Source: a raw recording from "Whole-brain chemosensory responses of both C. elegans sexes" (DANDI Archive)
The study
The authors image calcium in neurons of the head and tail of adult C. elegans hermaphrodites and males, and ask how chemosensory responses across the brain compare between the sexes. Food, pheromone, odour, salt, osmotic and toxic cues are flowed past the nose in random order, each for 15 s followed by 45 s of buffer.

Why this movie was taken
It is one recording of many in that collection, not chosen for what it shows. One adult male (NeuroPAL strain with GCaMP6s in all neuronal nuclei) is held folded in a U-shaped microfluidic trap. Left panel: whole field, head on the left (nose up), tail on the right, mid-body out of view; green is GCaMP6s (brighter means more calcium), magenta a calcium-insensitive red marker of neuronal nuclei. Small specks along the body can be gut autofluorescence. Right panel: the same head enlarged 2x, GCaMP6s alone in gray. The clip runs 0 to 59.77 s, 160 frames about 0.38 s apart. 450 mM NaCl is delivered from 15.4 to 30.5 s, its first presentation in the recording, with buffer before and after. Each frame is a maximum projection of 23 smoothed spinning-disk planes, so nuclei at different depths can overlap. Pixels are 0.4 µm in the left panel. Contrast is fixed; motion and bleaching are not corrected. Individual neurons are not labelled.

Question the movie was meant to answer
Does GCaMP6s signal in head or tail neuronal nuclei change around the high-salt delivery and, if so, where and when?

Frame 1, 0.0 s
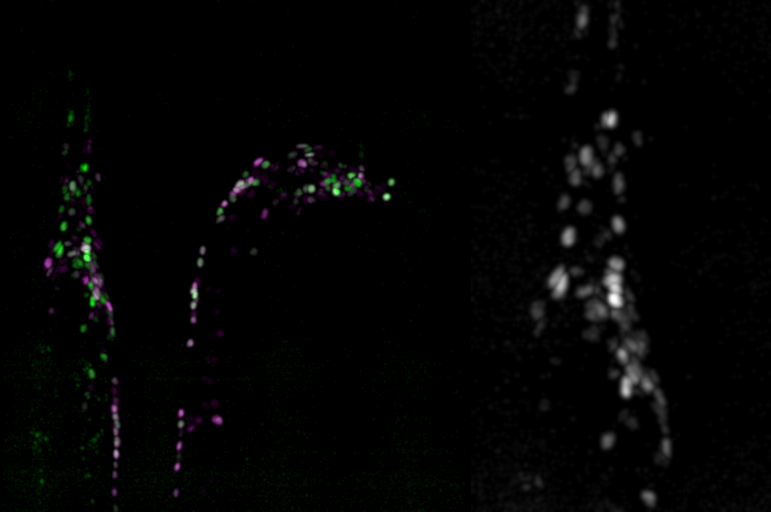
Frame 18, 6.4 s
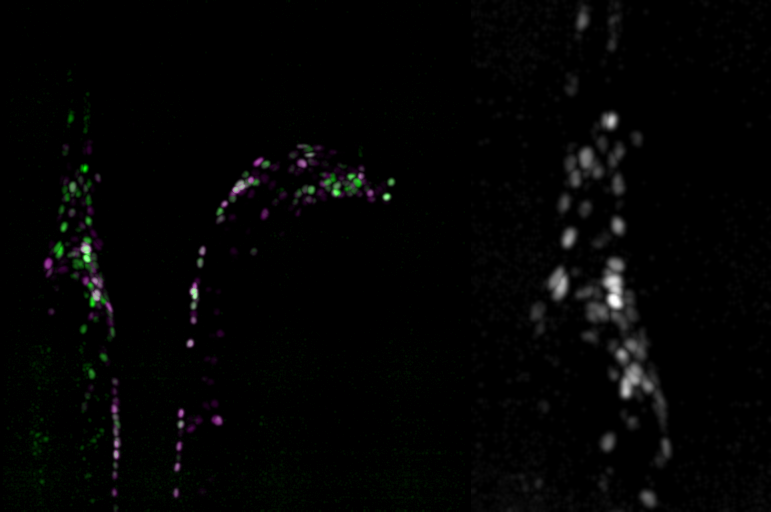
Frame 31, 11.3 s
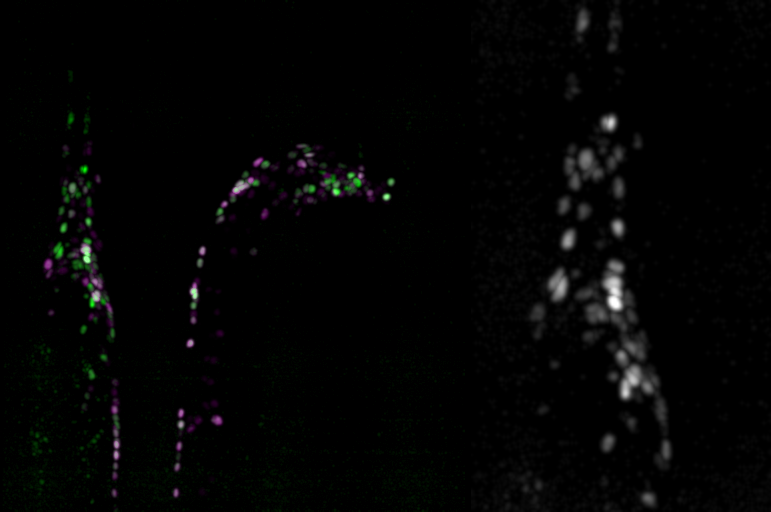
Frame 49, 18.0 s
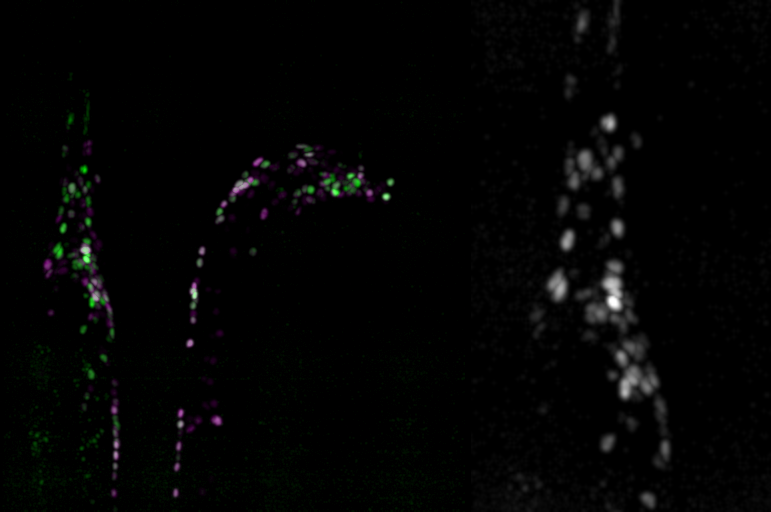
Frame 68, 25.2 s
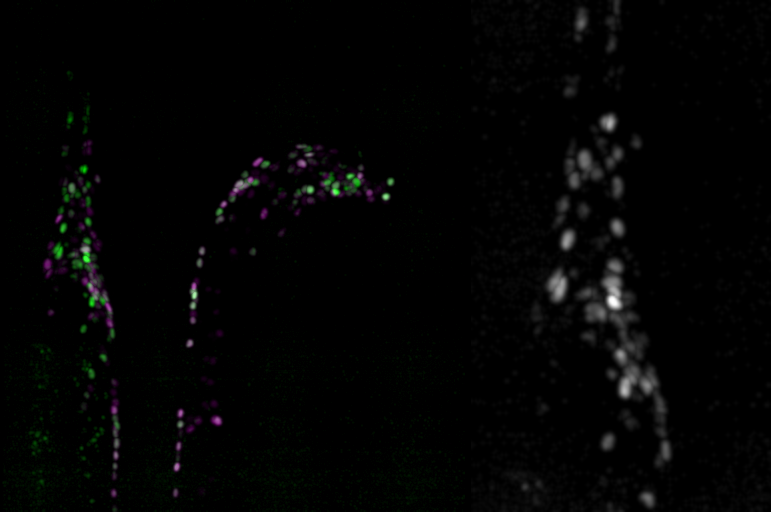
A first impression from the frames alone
The supposedly calcium-insensitive marker carries the calcium-like dynamics. Seen: the signal supplied as the red marker rises and falls in individual nuclei with salt and at each state switch, often more steeply than labelled GCaMP6s. Neighbouring nuclei change in opposite directions, so shared movement or bleaching cannot explain it. The earlier measurements found labelled GCaMP6s carrying the salt responses at only about 7% of the size in raw units, and the same pattern in three other recordings. Inference: the channel labels are probably exchanged, with some leakage. Any ratio or motion correction that treats the marker as fixed would shrink or invert true responses.

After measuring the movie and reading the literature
The two colour labels appear to be swapped
In these six worm recordings the signal labelled as a fixed red reference changes like a calcium sensor, and the signal labelled as the calcium sensor mostly carries a faint copy of it, so the two channels were probably exchanged.

First, what is missing. Filter wavelengths, the published traces and the raw 3D stacks would settle which channel is which, and none could be read. The record leaves indicator and excitation blank, and the paper was not found. The exchange is therefore an inference from pixels, about 90% likely.

What is seen is that the signal labelled as a fixed marker changes in 122 of 722 unclipped nuclei in six recordings, 31 of 118 in this male. The labelled GCaMP6s changes with it: slope positive in 120 of 122, correlation above 0.8 in 100, and above 0.5 in 117 after lateral shift is regressed out. It gains 0.057-0.068 units per magenta unit in every movie, including plain buffer. Magenta has the larger fold change in 98 of 122, though these were chosen on magenta; among 49 main-movie nuclei bright in both channels the difference is modest, 24 against 19 changing over 1.5-fold.

The direction comes from static brightness. A marker contaminated by GCaMP6s could not be dimmer than its share of leaked green, yet 534 of 722 nuclei are more than 20% below that bound. The opposite bound, expected if magenta leaks into green, is broken by 134. That is far fewer, but enough to reject one constant leak coefficient. Nuclei bright in green and dim in magenta change in green in 24 of 149; the converse class changes in magenta in 58 of 121. In the main movie alone this comparison is equivocal, 4 of 11 against 8 of 25. A mixture of sensor signal in both channels is therefore the chief rival.

Could processing have made it? Display mixing is excluded by the gray head panel. Each channel is a separate maximum through depth, so overlapping nuclei can distort slopes, but 93 of 94 nuclei without a detected neighbour within 9 px show the same sign and similar slope. Depth motion, background subtraction and hidden overlap remain untested. The one-minute excerpt limits salt claims: one nucleus rises from 3.1 to 27.4 during salt, but as many nuclei step at 8 s as at 15.4 s. Opposite neighbours are a minority, 3 of 21 pairs.

For re-users, labelled G/R falls as magenta rises in 22 of 33 dynamic nuclei here and 80 of 96 in the other five movies; it rises in 3 and 12. Activations could thus look like inhibitions. The nearest opened work, PMC9518861, takes red to hold no neural signal, which fails under these labels. What remains is a probable labelling artefact, not new biology, and no evidence that the authors' analysis is wrong.

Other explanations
1. Labels right, GCaMP leaking into the marker (~2%). R's swing is about 15x G's, and 534 of 722 nuclei are below the bound this needs.
2. Both channels contain substantial calcium-sensor signal, through filters or excitation, without a simple exchange (~6%). For: 134 of 722 nuclei break the simple leak bound and the main-movie bright/dim test is equivocal. Against: static patterns differ, and G-bright, R-dim nuclei are mostly stable in G (125 of 149).
3. Motion, focus or bleaching (~1%). Shift explains median 7-27% of R variance per movie; correlation survives regression in 117 of 122. Last/first R 0.94-1.02. Depth motion untested.
4. Display or codec mixing (<1%). R coefficient in left G, given right-panel G, is -0.002 to +0.005.
5. Photoconverted GCaMP (<1%). PMC4575167 reports lower calcium sensitivity after conversion; here R fold is larger in 98 of 122.
6. Marker truly calcium-, pH- or volume-sensitive (~1%). Occurs in buffer and food too, so salt osmosis is not the cause.

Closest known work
Nearest opened: PMC9518861 (passages): two-channel worm imaging where red and GCaMP correlate through shared motion and red is taken to hold no neural signal; no match for 'bleed' or 'crosstalk'. Same: correlated channels in worm neurons. Differs: the 'red' has the larger changes, and lateral motion does not account for them.
PMC4575167 (passages): red photoconverted GCaMP reports calcium less sensitively. Differs: here more sensitively.
PMC8367385 (passages): segmentation on tagRFP, never GCaMP; tagRFP-T at 561 nm excitation, 589-625 nm. The usual arrangement, no swap.
PMC11228852 (passages): NeuroPAL + GCaMP6s segmented on tagRFP-T; its crosstalk is optical stimulation.
What is left as new: only a probable label error in these six movies, not biology.

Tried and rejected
Strict G = static + constant k x R: rejected as exact (134 of 722 below 0.8kR; pooled variance explained 62-83%). Salt-locked population response: not shown. Statement that G-bright, R-dim nuclei are nearly static: narrowed, since 24 of 149 change >1.3-fold in G and the main movie does not discriminate. Slopes of 0.10-0.12 used the wrong magenta ceiling and are superseded. Ratio inversion is not universal: G/R rises with R in 0-6 nuclei per movie.

